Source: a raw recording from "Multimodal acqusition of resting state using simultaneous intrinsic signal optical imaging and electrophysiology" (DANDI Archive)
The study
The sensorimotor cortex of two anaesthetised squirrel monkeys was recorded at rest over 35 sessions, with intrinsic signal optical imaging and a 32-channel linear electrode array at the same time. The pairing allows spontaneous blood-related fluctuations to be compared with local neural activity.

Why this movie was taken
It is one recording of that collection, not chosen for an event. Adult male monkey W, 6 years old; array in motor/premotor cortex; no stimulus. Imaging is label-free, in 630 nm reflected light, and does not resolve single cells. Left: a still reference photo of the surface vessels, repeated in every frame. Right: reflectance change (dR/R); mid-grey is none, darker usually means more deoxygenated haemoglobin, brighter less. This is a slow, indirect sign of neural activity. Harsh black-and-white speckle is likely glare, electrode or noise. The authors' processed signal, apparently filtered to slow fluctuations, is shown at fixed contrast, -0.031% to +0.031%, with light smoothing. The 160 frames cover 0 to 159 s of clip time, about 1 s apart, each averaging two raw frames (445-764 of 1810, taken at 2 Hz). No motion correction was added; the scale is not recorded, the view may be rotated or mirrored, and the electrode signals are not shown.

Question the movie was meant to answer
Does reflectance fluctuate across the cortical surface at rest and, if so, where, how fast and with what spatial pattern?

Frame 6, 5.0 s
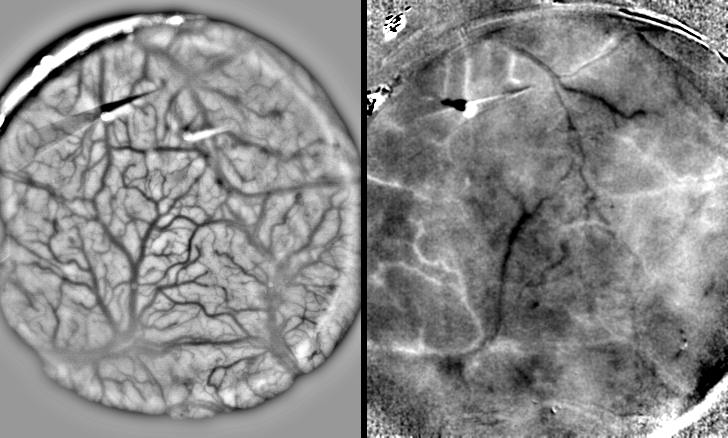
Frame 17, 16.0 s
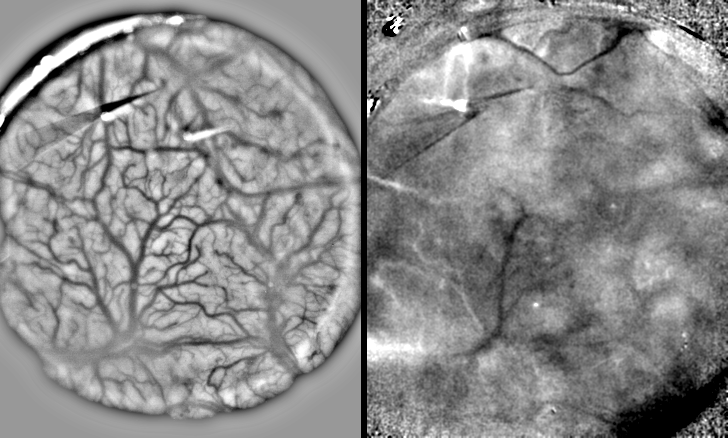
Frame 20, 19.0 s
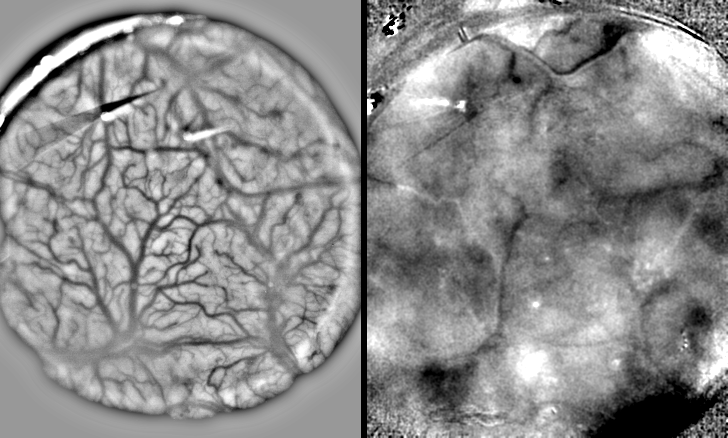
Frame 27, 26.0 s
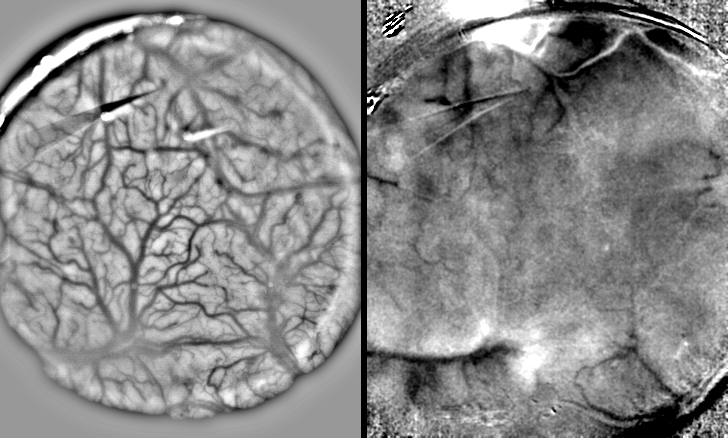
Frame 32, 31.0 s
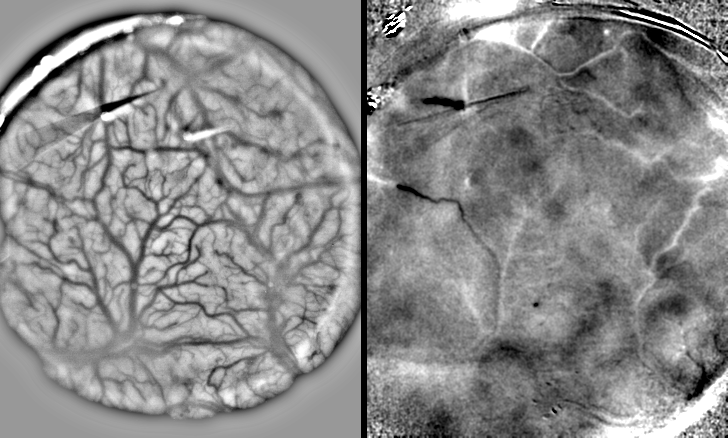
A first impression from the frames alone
One cortical site repeatedly reaches extreme states of both signs. Frames: a compact, diffuse-edged focus is dark at 4-5 s, among the brightest tissue at 18-22 s, the darkest tissue at 45-46 s, and dark again at 154 s, at nearly the same place each time. The notes treated these as separate events. Established: 630 nm tissue darkening usually means more deoxyhaemoglobin or more blood. Inference: this site may have unusually labile supply or activity, such as one penetrating-arteriole territory or a cortical module, rather than hosting chance patches. Fluid or a bubble above the cortex, or window-edge tilt, is the main rival.

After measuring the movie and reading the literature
Cortical patch swings both ways, not persistently extreme
One small patch of resting monkey cortex swung repeatedly dark and, mainly once, very bright, but across four recordings of the same cortex it was unusually variable in only two, so a permanently unstable site is not shown.

Needed but impossible here: the full 1810-frame variance map, the electrode traces and a second wavelength. Of the tests that could be run, the main one went against a persistently extreme site: its variance is unusually high in only 2 of 4 sessions of the same cortex.

What is seen is real. Beside the lower venous confluence, one patch is near the darkest tissue at 1-5, 9-14, 31-36, 43-50, 108-112, 134-140 and 152-157 s, and the brightest at 17-27 s. Six of nine measured dark or bright extrema fall within about 11 pixels of its centre; those at 5, 14 and 111 s do not. The central tissue's highest variance peak is there. Most of that variance comes from the first 53 s; afterwards no peak remains at the site.

Swinging to both signs is not special. Surrogates with the same spatial components and spectra did it in 97 of 100 runs, though they cannot say why variance is high here.

Three other monkey W sessions show the same vessels and were registered. The site is at the 98.5th percentile in one and the 63rd and 72nd in two. Two neighbouring peaks nearer the large vein repeat better. In favour of something fixed, a small variance bump lies within 5 pixels in 3 of 3 sessions once broad background is removed, against 0.3-1.5% of random points, but in only 2 of 3 without filtering. The filter was chosen after the fact, the bumps are modest in rank, and in the main movie the filtered peak shifts 7-10 pixels.

The cause is untested. An ordinary, briefly strong patch of spontaneous blood-related fluctuation fits best. The lower-right edge shares 37% of the trace's variance, with opposite sign, so an optical or fluid contribution is not excluded; removing it leaves the site at the 97.5th percentile. Shift regressors correlate weakly; blur reaches 0.45.

Could processing have made it? The authors' slow filtering, and apparent removal of the frame mean (full-frame mean sd 0.0002%), favour smooth swings of both signs and can oppose distant regions. Clipping hides peak sizes and slightly lowers measured variance. Averaging two raw frames is negligible for such slow signals. The 160-s excerpt matters most: a site can look extreme because a large episode fell within it.

The record does not report this. The nearest opened paper shows localised slow haemodynamic oscillations in human sensorimotor cortex (PMC6099526). What is left as new is a description of one site in one monkey.

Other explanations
1. Fixed labile territory or cortical module (about 18%). For: bump at 4.1, 1.0 and 2.0 px in the three other W sessions (20-px background filter); random tissue points have a bump within 5 px in all three in 0.7% of cases (1.5% with a 12-px filter, 0.3% with 35 px). Against: this test was chosen after seeing the maps; unfiltered only 2 of 3 (nearest in rec_16217869 is 30 px away); the bump ranks 7th to 11th in one session and 14th to 21st in two; in main the filtered peak moves 7-10 px; 13 of 71 main peaks recur in at least 2 of 3 sessions. The partner patch at (228,355), r 0.77, 0.75, 0.44, 0.76, exceeds the distance-matched 95% level in only 2 of 4.
2. Fluid, bubble, window tilt or edge effect (about 13%). For: r -0.59 with the edge; edge alone explains 37% of the trace, four edge traces 44%; the edge saturates in the same minute. Against: after regressing them out the site is still at the 97.5th and 97.9th percentile, and six extrema stay in place. Regression is approximate because edge traces are clipped. Not excluded.
3. Motion or focus change (about 4%). Correlation with x shift, y shift and blur: -0.03, 0.16, 0.45 in main; 0.31, -0.10, 0.35 in rec_16217864. The model explains only 7% and 3% of fine-scale variance.
4. Display and processing. Covered in the full report; they can shape signs and slowness but not easily place a compact peak.

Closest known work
Nearest, PMC6099526 (opened, passages read): slow haemodynamic oscillations confined to local regions of human cortex, mostly sensorimotor, stationary over 4-10 min. Same: localised slow optical haemodynamic fluctuation. Differs: human, hyperspectral, regions defined by frequency.
PMC4460034 (opened, passages read): high low-frequency fMRI amplitude does not mean high reliability, with poor reliability in primary motor cortex. Same lesson; human, coarser.
PMC5167001 (opened, passages read): fluctuation amplitude and seed connectivity by fMRI in anaesthetised squirrel monkey S1. Same species and a similar state; concerns isoflurane dose.
PMC4922613 (abstract only): local plus global haemodynamic components in mouse visual cortex. PMC11075123 (abstract only): resting networks in awake squirrel monkeys.
Left as new: only the per-site description and its cross-session check in one monkey. A squirrel monkey columnar resting-state study recalled from memory was not found and remains a lead.

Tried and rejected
SIFT was unavailable; template search plus affine refinement was used. Scores 0.67, 0.52, 0.56 for the W movies against at most 0.28 for CS; refined correlations 0.55, 0.45, 0.46.
Rejected as evidence for a special site: two-signed extremes, the repeatable seed map, the partner patch (2 of 4 above chance level), and bump recurrence as unique (13 of 71 main peaks recur in at least 2 of 3 sessions). Whole sd maps agree weakly between sessions (rank r -0.09 to 0.45), although half-clip maps agree within a session (0.54-0.70).
Limits: 160 s of about 900 s per session, one wavelength, no electrode data, one animal, site chosen after seeing the main clip.

